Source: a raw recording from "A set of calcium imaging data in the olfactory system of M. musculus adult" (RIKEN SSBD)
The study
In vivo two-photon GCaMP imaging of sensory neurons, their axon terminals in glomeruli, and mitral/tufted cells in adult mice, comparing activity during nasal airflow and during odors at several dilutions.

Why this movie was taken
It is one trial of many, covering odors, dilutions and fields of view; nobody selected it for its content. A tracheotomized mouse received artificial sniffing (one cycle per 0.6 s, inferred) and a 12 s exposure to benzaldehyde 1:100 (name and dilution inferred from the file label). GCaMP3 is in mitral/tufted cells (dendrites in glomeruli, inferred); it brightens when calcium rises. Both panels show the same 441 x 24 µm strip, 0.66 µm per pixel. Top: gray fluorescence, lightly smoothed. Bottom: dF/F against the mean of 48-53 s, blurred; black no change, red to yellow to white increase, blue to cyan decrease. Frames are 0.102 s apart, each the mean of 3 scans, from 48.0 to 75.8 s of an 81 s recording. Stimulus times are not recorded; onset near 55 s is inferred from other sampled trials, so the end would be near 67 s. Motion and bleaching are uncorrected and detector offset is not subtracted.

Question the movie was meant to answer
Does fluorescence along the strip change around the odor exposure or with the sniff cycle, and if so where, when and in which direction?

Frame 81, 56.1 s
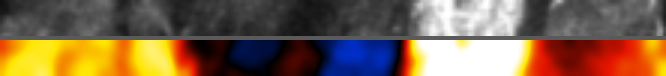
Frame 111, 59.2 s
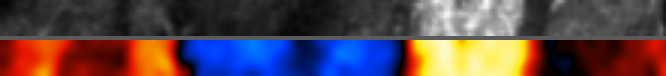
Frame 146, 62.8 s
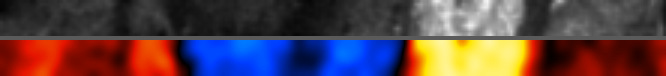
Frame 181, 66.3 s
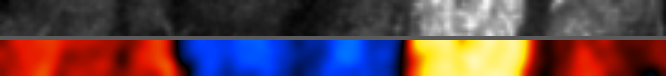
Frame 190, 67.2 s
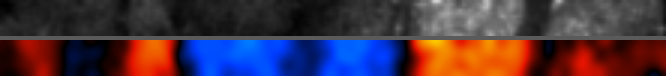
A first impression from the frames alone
An oblique process beside the small domain fires with the leader, in the opposite sniff phase to the domain it crosses. Seen: when the leading glomerulus is high (55.9, 56.7, 58.3, 60.6, 63.1, 65.4, 66.2 s), the gain near the small domain lies along an oblique streak that ends in a spot inside the edge of the mottled glomerulus. When the leader is low (59.2, 62.3, 62.8, 64.6, 67.0 s), the spot shrinks or vanishes and the block-like body of the small domain is elevated instead. The notes treat this as one late domain. Inference: two labelled elements with different sniff timing overlap here, for example a tufted cell dendrite belonging to the far-end glomerulus passing beside a late glomerulus. Out-of-focus light from this process could also supply part of the mottled glomerulus's weak leader-timed ripple, which is largest when the spot is largest and disappears with it at odor end. The lost rhythm of the mottled glomerulus may then be more complete than it looks.

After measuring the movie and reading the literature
Thin fiber rhythm opposes the small domain's body
During the odor, a thin bright fiber and a nearby spot at the edge of a small patch of mouse olfactory bulb pulse with each sniff roughly a third of a cycle away from the body of that patch and close to the timing of other strongly responding patches.

In this strip through mitral/tufted dendrites, neighbouring glomeruli pulse at different moments of a 0.6 s artificial sniff during benzaldehyde. The question was whether a thin oblique fiber and a spot beside the small late domain follow a different clock from the domain they border.

First, what could not be tested: no z-stack, no unsmoothed scans, no second field or animal. The fiber's owner is therefore inferred.

What is seen is clear. In the gray panel the domain body lags at -140° relative to the strongest glomerulus, the lower fiber at -24° and the spot at -32°. Cycle by cycle, the fiber differs from the body by more than 60° in 17 of 17 sniffs and the spot in 16 of 17, while tissue just left of the fiber does so in 0 of 17. Sniff-locked motion predicts under a tenth of the ripple; averaging three scans and row-by-row scanning shift phase by at most 20°. 'Opposite' is too strong: the gap is about 110-135°, and the fiber's upper part is graded toward the domain's phase.

Trial 14, in the same plane, repeats it (17 of 17 cycles for both). Trials 12 and 11, less well matched, show the late domain and an early signal near the spot but not a resolved fiber; in trial 12 its place passes the test in only 7 of 16 cycles. So the fiber is in 2 of 4 trials, all one field and odor.

The interpretation is partly right. Two overlapping elements with distinct timing are shown. The fiber shares the far-left domain's phase, but the early domains are too alike to name a parent, and drift and adaptation match none cleanly. A sister element of the same domain remains possible. The fiber does not clearly end in the spot: they form a V, and their residuals correlate only 0.15-0.38 against 0.41-0.58 within each.

The spread-light idea fails for this movie. The mottled glomerulus's ripple is as large 50-90 px from the spot as beside it, while in trial 14 ripple around a similar spot falls away within about 20 µm. The early rhythm in the mottled glomerulus therefore does not come from this process; its cause is untested.

Mitral, tufted and sister cells with different sniff timing are established; the nearest paper opened is PMC7378796, with PMC6597857 and PMC5890244. The probable source paper could not be read. What remains is a clean local example, useful mainly as a caution that one region of interest can mix differently timed elements.

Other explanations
1. Sniff-locked motion: up to 0.19 px, too small; modulation not bipolar. About 2%.
2. Blur, dF/F display, frame averaging or scan skew: effect is in the gray panel; skew at most 20°; flank in the same rows and frames keeps the domain phase in 17/17 cycles. About 1%.
3. Streak is part of the small domain, as sister cells or mitral versus tufted elements of one glomerulus with different timing: fits the graded streak and its merging arch. About 30%.
4. Streak and spot are two dendrites of one cell below the strip: V shape for, low residual correlation against (noise limits this). About 12%.
5. Spot belongs to the mottled glomerulus: its pre-odor ripple follows it (-124 vs -122°), mostly removed by neighbour subtraction (3.57 to 1.11), which leaves the odor signal. About 15% for the spot.
6. Out-of-focus light from early domains: cannot give thin peaks, though it may supply the notch ripple and part of the spot. Under 3% for the streak.
7. Spread light from the process making the mottled ripple: under 5% for this movie.
Percentages are judgments and overlap.

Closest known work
Nearest: PMC7378796 (opened, passages): two-photon and whole-cell data showing mitral and tufted cells lock to different sniff phases. Same: output elements with different sniff timing. Differs: somata. Left as new: only that the difference is seen in a thin structure at the edge of a differently timed domain, in one field.
PMC6597857 (opened, passages): artificial inhalation; diverse timing of mitral and superficial tufted cells in one field. Differs: somata, neuropil, 0.25 Hz.
PMC5890244 (opened, passages): sister cells of one glomerulus respond with diverse timing; supports rival 3. Differs: electrophysiology.
PMC3610170 (opened, passages): sniff-locked M/T signals; diffuse signal attributed to lateral dendrites. Differs: population scale.
PMC5247448 (opened, passages): juxtaglomerular dendrites relative to glomerular borders. Differs: no activity timing.
PMC6325062 (abstract only): mitral primary dendrites connect to nearest glomeruli.
PMC12236928 (abstract only): early and late glomeruli in a sniff.

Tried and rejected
Edge shift: motion too small. Averaging and scan skew: too small. Spread light feeding the mottled glomerulus: profiled in 10-px bins in four movies; rejected here, short-range in trial 14. One element 'streak ending in a spot': residual correlations do not join them. Naming the parent by phase drift or adaptation: inconclusive. The fiber in trials 12 and 11: not resolved; raw streak box reaches a 60° gap in only 7/16 and 14/17 cycles, and the better counts after flank subtraction (16/16, 17/17) are not used as evidence, because subtracting a late flank by itself creates an early-looking signal. 'Lost rhythm more complete than it looks': not supported here; 3.5 units remain, 39% of the pre-odor 9.0, at -43 instead of -122°; in trials 12 and 14 it does nearly vanish (0.3-0.5).

